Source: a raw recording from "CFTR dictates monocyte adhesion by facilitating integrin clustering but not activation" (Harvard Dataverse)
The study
The authors ask how CFTR, the channel mutated in cystic fibrosis, affects monocyte adhesion and the integrins involved. This collection of flow-chamber recordings covers three experiment days, with or without the chemokine CCL2 and with 0, 10 or 50 µM CFTR inhibitor.

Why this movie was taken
It is one field of the condition without CCL2 (inferred from the folder label) and with 50 µM CFTR inhibitor (compound and timing not recorded), filmed on 2022-09-14. 'Rolling' is the name of the assay, not a description of each cell. The monocytes' source is not recorded; the paper describes a chamber coated with P-selectin and ICAM-1. Greyscale is transmitted light with DIC-like relief; nothing is fluorescently labelled, so integrins cannot be seen. Dark bands at the top or bottom, where present, appear to be channel walls. Single view, 512 x 512 pixels, about 0.97 µm per pixel (inferred). 200 frames, 0.3 s apart, 0 to 59.7 s; every third raw frame is shown, without registration or shading correction. Shear stress and time since flow began are unknown. Flow direction is not recorded for this file; it is right to left in most recordings of the study. Cell density differs between fields.

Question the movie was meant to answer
How do monocytes treated with CFTR inhibitor, without CCL2, behave on the coated surface under flow: do they move, stop or detach, and how fast?

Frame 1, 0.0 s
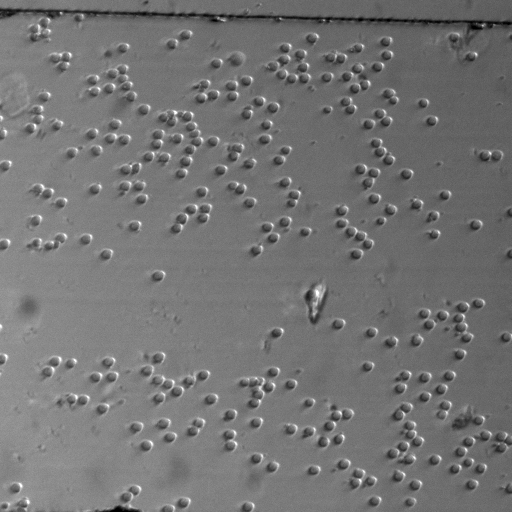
These are monocytes settled on an artificial vessel wall coated with P-selectin and ICAM-1. In this kind of system, PSGL-1 on the monocyte forms fast, short-lived bonds with P-selectin, so flow makes the cell roll as bonds break at its rear and form at its front. Firm arrest requires integrins, chiefly LFA-1 and Mac-1, to shift into conformations that hold ICAM-1. Chemokines such as CCL2 normally trigger that shift within seconds. CCL2 is absent here and CFTR is inhibited, so the movie asks whether the cells still roll, stop without chemokine, or let go.

A couple of hundred cells already lie in one focal plane, consistent with contact with the coated surface. Nearly all are round, roughly 12 µm across, and none has clearly flattened or extended a broad lamella, so they have not progressed to spreading or crawling. Many sit in pairs, short strings and loose clusters, with a sparser zone between two populated regions. The grouping could come from arriving cells being captured by attached ones, from uneven coating, or simply from settling. A single frame cannot separate slow rolling from arrest, and round shape fits both; displacement over the next seconds will decide.

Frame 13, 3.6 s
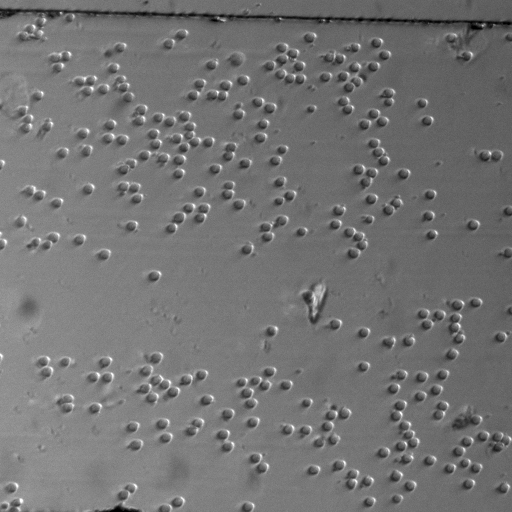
The monocytes are rolling, not firmly arrested: nearly all creep the same way while debris and the channel wall stay put, so flow probably runs right to left here. Many isolated cells advance only 2-8 µm in 3.6 s, roughly 0.6-2 µm/s, less than one cell diameter. A minority cover 14-20 µm, about 4-6 µm/s. A few, including one touching pair, barely move and could be arrested or merely paused.

Such slow, directed motion by round cells fits P-selectin bonds being renewed at the front as they break at the rear. Integrins bound weakly to ICAM-1 may add drag, but unlabelled cells cannot show this, and dense P-selectin alone could suffice. Differences in bond number or ligand density probably create the spread in speed.

That spread also reshuffles the groups: in one crowded string, a faster cell pulled ahead and drew alongside a slower neighbour. Some clusters are therefore transient encounters, not stable aggregates.

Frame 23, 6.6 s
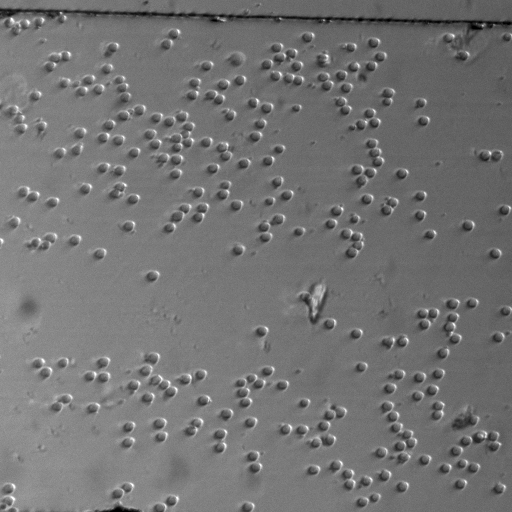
The monocytes keep rolling, but many now clearly move in steps: a sudden release, then renewed braking. In one touching pair, the trailing cell passes its neighbour, covering about 14 µm between 4.2 and 4.5 s, then slows within about a second to roughly 2 µm/s, while the overtaken cell barely advances. A cell in another trio slips round its neighbour between 5.7 and 6.6 s.

Probably the passing cell, riding over or around its neighbour, loses some P-selectin bonds and is pushed by faster fluid above the wall, until new bonds brake it ahead. Contact alone is not a strong trap, which supports the earlier view that many clusters are transient.

Most other cells advance only about 1-2 µm/s. One isolated touching pair shows no measurable movement, so firm adhesion without chemokine is possible, though 3 s cannot exclude a long pause. No cell visibly spreads, and the released cells I could follow were recaptured rather than lost.

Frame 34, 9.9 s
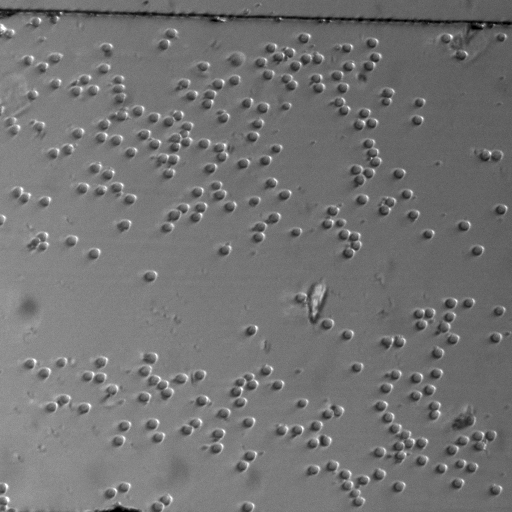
The monocytes are still rolling in steps, and releases again happen within groups. One cell leaves its trio with a jump of about 14 µm between 7.2 and 7.8 s, then slows to a few µm/s without being lost. In a stacked pair, one cell slides out ahead, covering about 10 µm in the first 1.2 s, then creeps at about 2 µm/s. This fits a brief drop in P-selectin bonds followed by rebinding, with neighbours perhaps holding some cells off the coating until they slip free.

The reverse also occurs: in another trio, a trailing cell catches its almost stationary leader and the group compacts, so speed differences build clusters as well as break them.

Isolated cells differ too, from about 0.8 to 5 µm/s, so crowding cannot explain all the spread. The isolated touching pair has now shown no measurable movement for over 6 s, making stable adhesion without CCL2 more likely for it, whether by integrin or dense selectin bonds. No cell visibly spreads.

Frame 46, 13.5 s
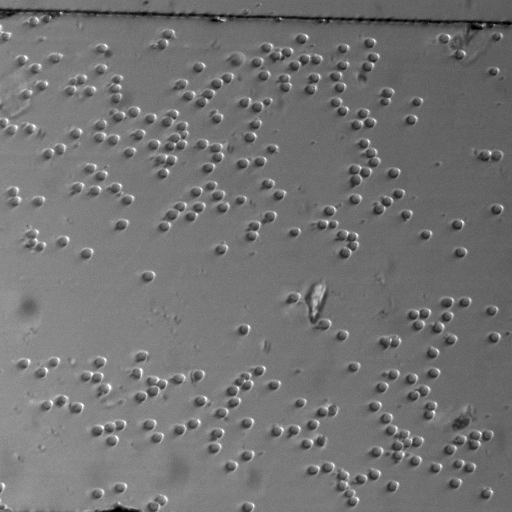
The monocytes still roll without settling into arrest, and the population is being replenished from upstream. A cell enters at the upstream edge at about 12.3 s and advances roughly 8 µm/s while staying in focus, much faster than most resident cells. It is probably already rolling, with fewer P-selectin bonds.

Isolated cells still differ widely: one covers about 16 µm (4-5 µm/s), another roughly 1 µm. Faster cells run into slower ones: a small cell travels about 18 µm and reaches its downstream neighbour, so encounters keep making groups. By 13.5 s two extra cells lie just downstream of an attached one, forming a touching string. No nearby rolling cell accounts for them, so they may be fresh captures from the flow, perhaps aided by that cell, though their hold is untested.

The isolated touching pair has not moved for about 10 s, strengthening the case for rare firm adhesion without CCL2. I see no clear detachment or spreading.

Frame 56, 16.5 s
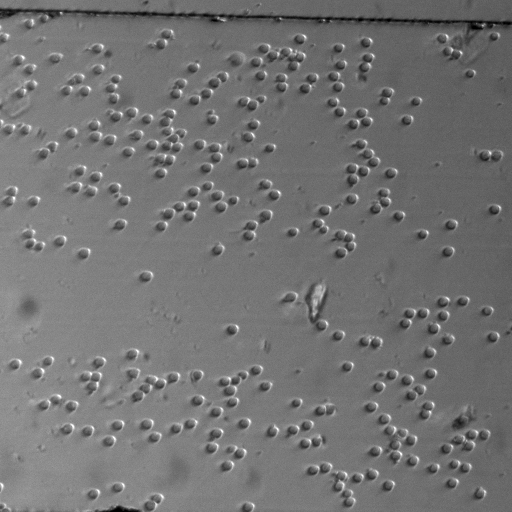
The monocytes keep rolling, and some now visibly climb over their neighbours. In one crowded chain, a cell goes out of focus at about 15.0 s and is replaced at the front of the chain, roughly 20 µm downstream, by 15.6 s. This supports the earlier idea that a monocyte can leave the coating, be carried by faster fluid, then rebind P-selectin ahead. A touching pair near the embedded debris shows a similar sequence: it holds still until 14.4 s, overlaps at 15.0 s, and lies side by side downstream by 15.6 s. It then slows to about 4 µm/s, so it was paused, not firmly arrested.

Round shape has one exception. A cell that has crept clear of the embedded debris at about 1 µm/s is now drawn into a teardrop, with a small knob dragging behind it. This is probably a tail or membrane tether resisting the flow, not spreading.

Capture also continues. A faint streak at 14.4 s, probably a free-flowing cell, precedes an extra cell touching a roller by 15.0 s; both then creep on, consistent with cell-assisted capture. Elsewhere, the downstream two cells of a three-cell string run ahead by about 10-40 µm, leaving the third behind.

The isolated pair remains still after about 13 s. No spreading is evident.

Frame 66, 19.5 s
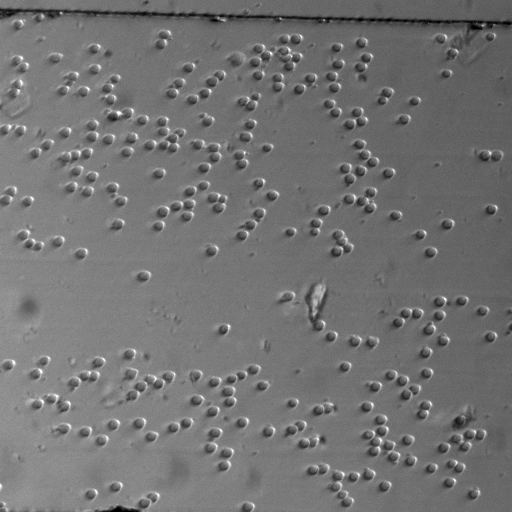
The monocytes keep rolling by slip and rebraking, and one release now shows the whole cycle. In the upper population, the front cell of a touching pair comes free and loses focus at 18.3 s. It drifts about 26 µm in the next 0.3 s, still blurred, then settles beside another cell about 60 µm downstream by 18.9-19.2 s. Blur at nearly 90 µm/s followed by a sharp stop fits a cell lifted off P-selectin into faster fluid and then recaptured.

Crowded groups produce still larger releases. Between 18.9 and 19.2 s, a short row of about three cells leaves a dense cluster, and a similar row appears about 75 µm downstream. The simultaneous loss and gain make joint release and recapture likely, though identities cannot be matched. In the lower upstream chain, two neighbours overlap and blur at 17.1-17.4 s, again consistent with climbing.

The pair released near the embedded debris now splits: its leader moves about 4-5 µm/s until 18 s, then slows to about 2 µm/s, consistent with new bonds braking it. One cell disappears from a group near the upstream edge by 17.1 s without a clear destination, so detachment is possible.

The stationary pair has held for about 16 s. No cell clearly spreads.

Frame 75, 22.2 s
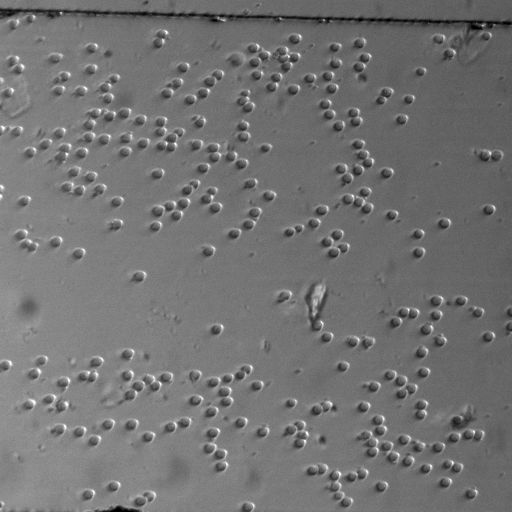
The monocytes still roll, and the coating holds some contacts only briefly. A small body, probably a cell from the flow, appears just downstream of an isolated roller at 20.7 s, still touches it at 21.3 s and is gone at 21.6 s, while the roller creeps on. This looks like a failed capture: too few P-selectin bonds formed, or a brief cell-cell tether broke. I cannot see where it went.

Release does not need a crowd. An isolated cell toward the upper channel wall advances at about 5 µm/s until 21.3 s, gains about 10 µm by 21.6 s, then runs on at roughly 11 µm/s to the end of the interval, round and in focus. Chance loss of some of the few bonds holding it probably suffices; no neighbour is involved, and it has not yet been braked again.

Climbing also recurs: two overlapping cells in the upper downstream group lie side by side by 20.4 s, the front one about 18 µm ahead. The stationary pair has now held for about 19 s, still the best candidate for firm adhesion. No cell clearly spreads.

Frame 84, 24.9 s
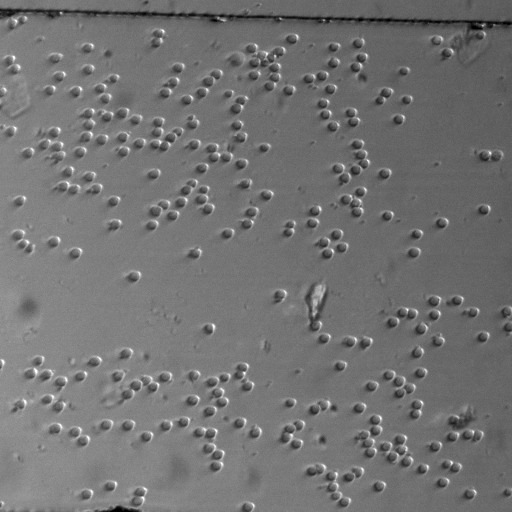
The monocytes keep rolling, and this interval shows mainly how speed differences between cells gather them into groups. In the upstream lower cluster, a trailing cell runs up to the cells ahead at roughly 10 µm/s within the first 0.6-0.9 s, then slows almost to their pace. The slower cells probably obstruct it while new P-selectin bonds form. A trailing cell also catches its partner in a two-cell group above the debris, ending alongside it.

Groups still lose members: one of a touching lower pair is missing by 24.9 s and an extra cell lies about 35 µm downstream, consistent with release and recapture, though identities are unmatched. Another extra cell appears at 23.4 s just downstream of a slow roller and is still there at 24.9 s; it is probably a fresh capture, held longer than the earlier failed one.

The teardrop cell beside the embedded debris now draws in its trailing knob by 24.3 s and rounds up, while its pace rises from about 1 to 2 µm/s. That fits release of a load-bearing tail or tether, as seen when tethers of rolling neutrophils break (PMC4928115).

Isolated cells still range from about 0.8 to 6 µm/s. The stationary pair has held for nearly 22 s. No cell clearly spreads.

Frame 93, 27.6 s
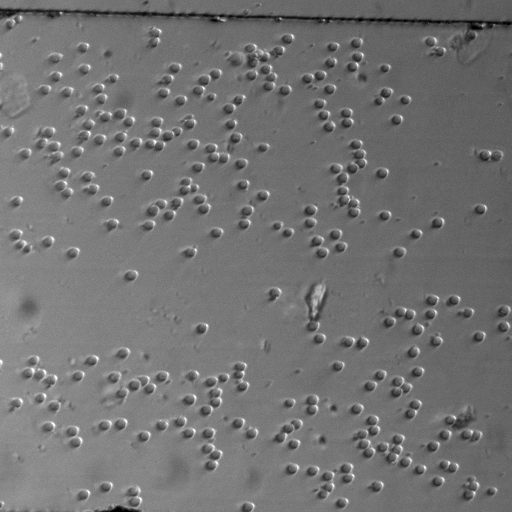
The monocytes keep rolling by slip and rebinding, and one pair shows a compact climb-over. In the lower crowded group, two touching cells overlap and blur at 25.2 s; by 25.8 s one lies about 14 µm ahead of the other, then it slows to roughly 3 µm/s. The rear position stays almost unchanged, so the trailing cell probably lifted over its slow neighbour, was pushed by faster fluid and rebound P-selectin.

Not every acceleration is a jump: an isolated cell creeps until 25.8 s, then covers about 13 µm over 1.8 s without blurring, as if it kept rolling with fewer bonds. Elsewhere a trailing cell draws level with its partner, while a small cell leaves its neighbour about 13 µm behind.

An extra cell touches a roller near the upstream edge by 27.6 s, probably a fresh capture. Two cells disappearing at the downstream edge simply roll out. The stationary pair has held for about 24 s. No cell clearly spreads.

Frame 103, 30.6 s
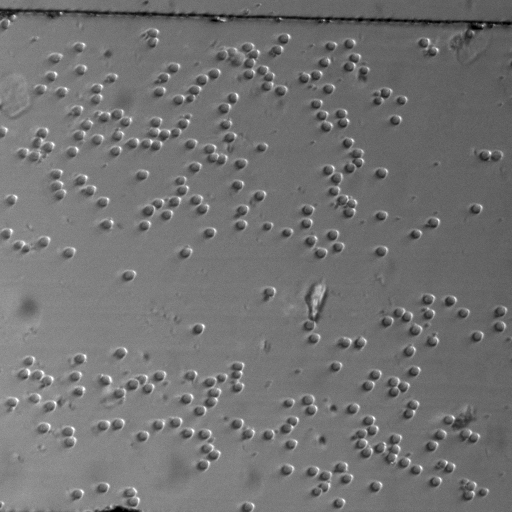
The monocytes keep rolling, and this interval separates two ways of going fast. Some run steadily: a small cell in the upstream half of the upper population covers about 20 µm at a near-constant 6-7 µm/s, then touches a slower string. Another small cell leaves its nearly stationary neighbour at about 3 µm/s. Such steady motion suggests these cells keep renewing P-selectin bonds but hold few at once, perhaps because small cells make less contact.

Others are released from piles. In the crowded upper cluster, cells overlap and blur at 27.6 s; one, probably two, emerge later and lie about 30 µm downstream by 30.6 s, moving roughly 10 µm/s, consistent with climbing and rebinding. In the lower population, one cell leaves a small group by about 12 µm.

A compact trio shows only two cells from about 28.5 s, with no clear destination, so overlap or detachment is possible. The stationary pair has held for about 27 s. No cell clearly spreads.

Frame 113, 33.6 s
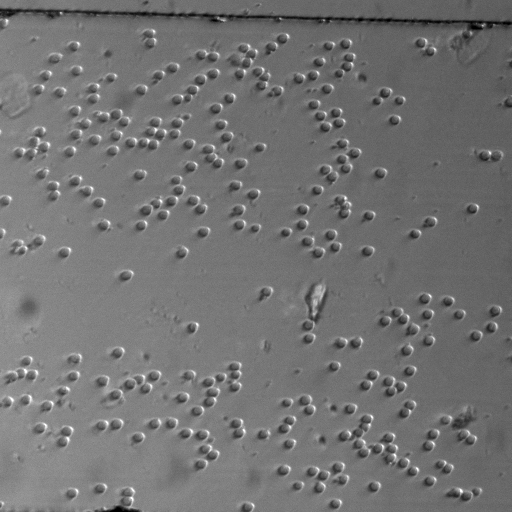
The monocytes keep rolling by slip and rebinding, and one release now shows how firmly renewed bonds can brake them. The two cells that emerged from the crowded upper cluster cover about 19 µm by 32.1 s, then advance only 1-2 µm over the next 1.5 s while staying round. Several new P-selectin bonds probably formed at once; an integrin contribution cannot be excluded, and the stop is too short to call arrest.

A cell upstream of them stays against a stationary dark spot, probably debris, until 31.2 s. It then moves about 13 µm past two neighbours by 32.1 s and continues more slowly at about 6 µm/s, so a physical obstacle may add to adhesive braking.

Release can also build gradually: one cell peels from a string at 4-5 µm/s, then reaches roughly 10 µm/s after 33.0 s without blurring, as if progressively losing bonds. The stationary pair has held for about 30 s. No cell clearly spreads.

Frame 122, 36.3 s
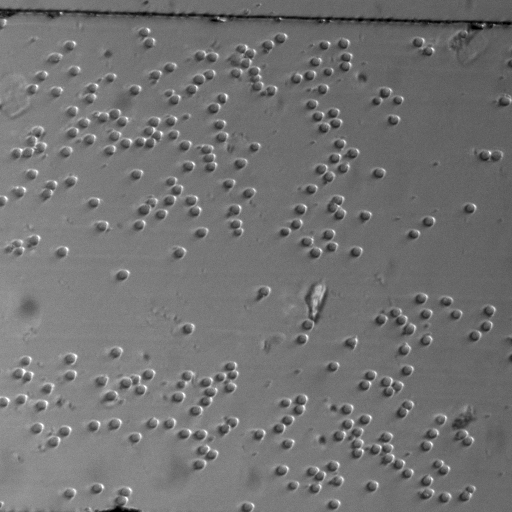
The monocytes keep rolling, and recapture after a jump can prove temporary. Below the embedded debris, a touching pair splits within a single 0.3 s step. Its leader is gone by 33.9 s, and an extra, slightly blurred cell lies about 46 µm farther on, just past a slow cell near the debris tip. That pace, at least 150 µm/s, means the leader probably lifted off entirely, passed that cell and rebound beside it, although a displaced or fresh cell is possible. The extra cell sharpens and holds until about 34.8 s, creeps about 6 µm by 36.0 s, then is replaced at 36.3 s by a faint smear downstream. Its few new P-selectin bonds probably failed; whether it will be caught again is not yet visible.

A small cell in the upper population creeps until 34.8 s, gains about 8 µm by 35.4 s without blurring, then slows alongside a neighbour. Small cells therefore do not always roll steadily, as I suggested earlier.

The stationary pair has held for about 33 s. No cell clearly spreads.

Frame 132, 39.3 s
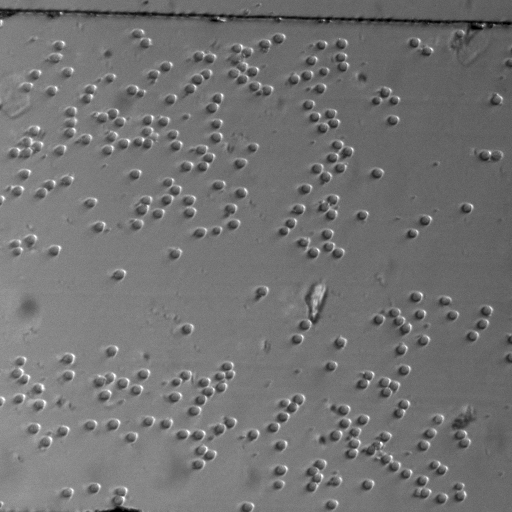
The monocytes keep rolling, and one small cell shows the stop-and-go cycle clearly without having to climb over a crowd. It leaves its neighbour in the upper population, gains about 13 µm by 36.9 s, nearly stops until 37.8 s, then covers roughly 15 µm more to reach the next cell downstream. It stays round throughout, so it probably lost and regained P-selectin bonds near the coating. A second small cell leaves its partner and advances about 20 µm with a similar brief slowdown, further weakening the idea that small cells roll steadily.

In a lower group, one cell joins from upstream while another leaves by about 14 µm, so clusters persist while exchanging members. A cell blurs among its neighbours in a nearby chain by 39.3 s, perhaps starting to climb.

The cell lost near the embedded debris does not clearly reappear; only a faint stationary mark remains there, so its fate is unknown. The stationary pair has held for about 36 s. No cell clearly spreads.

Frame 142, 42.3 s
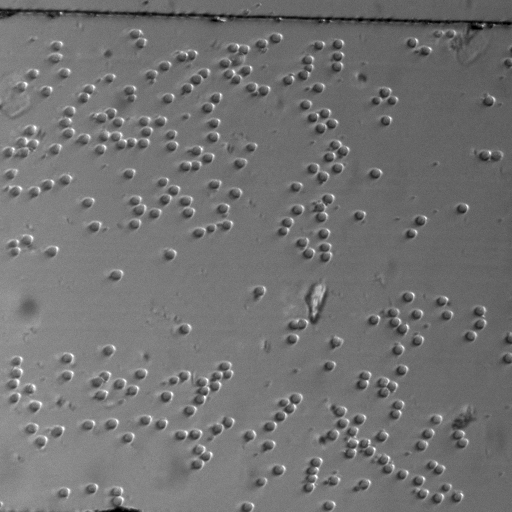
The monocytes keep rolling by slip and rebinding, and suspected climbs now reach their outcome. In the dense upper cluster, a blurred cell at the upstream side at 39.3 s lies over the row by 39.9 s. By about 40.8 s an extra round cell sits ahead, roughly 30 µm on, then slows to about 5 µm/s. The blurred cell in the lower chain also resolves into two adjacent round cells. Both fit a lifted cell being carried briefly by faster fluid before P-selectin catches it again.

Other movement stays close to the wall: a touching pair advances about 17 µm together, and a small cell slides around its slow neighbour to lie beside it.

At the debris tip, an extra cell appears between 41.7 and 42.3 s, touching the downstream side of a slow roller. It is probably a fresh capture aided by that cell, but its hold is untested. The stationary pair has held for about 39 s. No cell clearly spreads.

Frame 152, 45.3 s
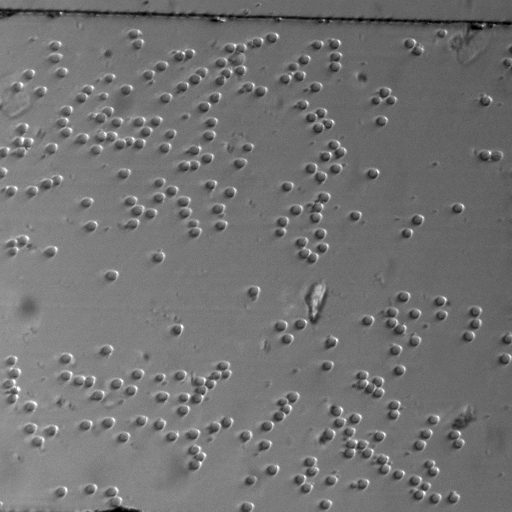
The monocytes keep rolling by slip and rebinding, and the cell recently captured at the debris tip now holds on its own. It still touches its slow helper at 42.9 s, separates by 43.2 s and covers about 8 µm by 43.8 s. It then advances only 1-2 µm in the next 1.5 s. The neighbour probably helped it land, but its own P-selectin bonds now seem enough to brake it.

A climb also joins two groups. In the lower population, the rear cell of a trio overlaps its neighbours at 44.4-44.7 s. By 45.3 s a cell lies about 22 µm ahead, wedged against the next pair to make a five-cell cluster. That pair probably blocks it physically while bonds re-form.

Elsewhere, a small middle cell leaves its string and gains about 15-18 µm, stopping beside the slow cell ahead. The stationary pair has held for about 42 s. No cell clearly spreads.

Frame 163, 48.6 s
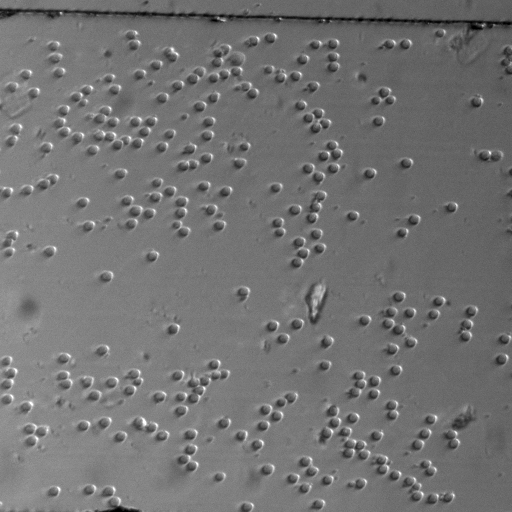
The monocytes keep rolling, and the coating now captures a flowing cell away from any neighbour. A faint streak at 45.9 s, in open space upstream of the upper population, is followed by a sharp round cell just downstream by 46.2 s, about 35 µm from the nearest attached cell. It then creeps only about 4 µm in 2.4 s. P-selectin bonds alone could brake it this fast; integrin help cannot be seen. A neighbour is therefore not required, but the surface may have helped: a tiny fleck fixed in its path until 45.6 s vanishes as the streak passes. The cell may have struck it and been slowed, and a small projection on its downstream side until 47.4 s could be that fleck.

Release remains varied. Near the upper wall, the rear cell of a pair jumps about 24 µm within 0.6 s, then creeps about 3 µm. In a lower trio, the middle cell slides between its neighbours, reaching the front by 48.6 s without blurring. Another cell leaves its pair after 48.0 s; a bright overlap about 70 µm downstream may be where it landed, but identity is unmatched.

The stationary pair has held for about 45 s. No cell clearly spreads.

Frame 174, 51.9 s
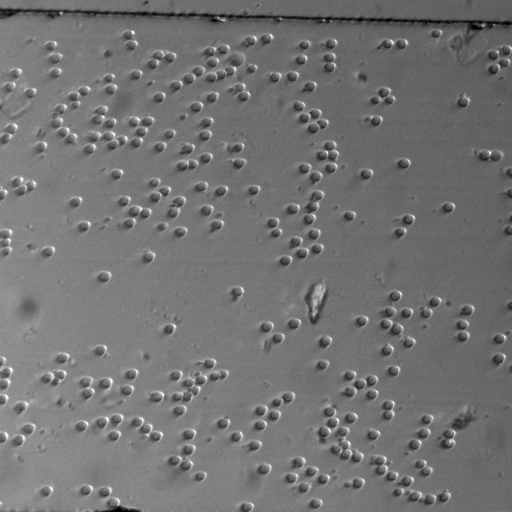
The monocytes keep rolling by slip and rebinding, but the cell just caught in open space now holds better than most. It creeps only about 3 µm in 3.3 s, just under 1 µm/s, with no neighbour to brake it. Several P-selectin bonds probably hold it; a weak integrin contribution cannot be excluded, and because it still creeps it is not arrested.

Another isolated cell in the upper population shows an unaided slip. It ends about 21 µm ahead while round and in focus, running at 7-8 µm/s between 49.5 and 51.3 s, then slowing to about 3 µm/s. Loss and renewal of a few bonds near the wall would explain this.

The bright overlap in the lower population probably was a landing or climbing cell: an extra round cell now lies about 22 µm ahead of it. In the lower four-cell cluster, cells overlap by 49.8 s, and one emerges at the front by about 51 s, another likely climb.

Climbing also builds groups: in an upper pair, the rear cell blurs at 49.5 s and by 49.8 s lies about 23 µm ahead, packed against a slow cell, while its partner gains only about 6 µm. The stationary pair has held for about 48 s. No cell clearly spreads.

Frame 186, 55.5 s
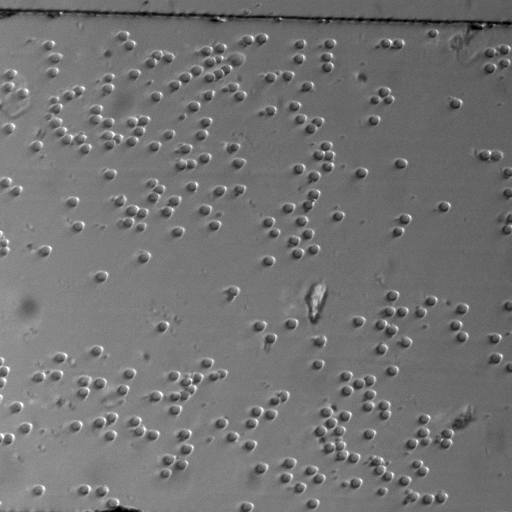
The monocytes keep rolling by slip and rebinding, and renewed release again need not mean lifting off. A cell parting from the string above the embedded debris creeps at about 3 µm/s until 54.3 s, then covers roughly 10 µm in 1.2 s while staying round and in focus. It probably lost some P-selectin bonds but kept rolling on the rest. In a lower four-cell group, the trailing cell appears to slip past its neighbours to the front, advancing about 34 µm.

In an upper group, one cell makes two releases in succession. It blurs at 53.1 s and lies about 22 µm ahead by 53.4 s, pauses beside a neighbour until 54.0 s, then jumps about 16 µm into open space by 54.3 s and nearly stops. The first looks like a climb; the second needs only lost bonds.

Beside the debris near the lower upstream edge, cells overlap until about 54.6 s; an extra cell lies about 20 µm downstream by 55.5 s, consistent with another climb-over and recapture. Another extra cell appears at 55.5 s between a touching pair and the cluster ahead. Fresh capture or recapture could explain it, and its hold is untested.

The isolated stationary pair has held for nearly 52 s, but such immobility remains exceptional. No cell clearly spreads.

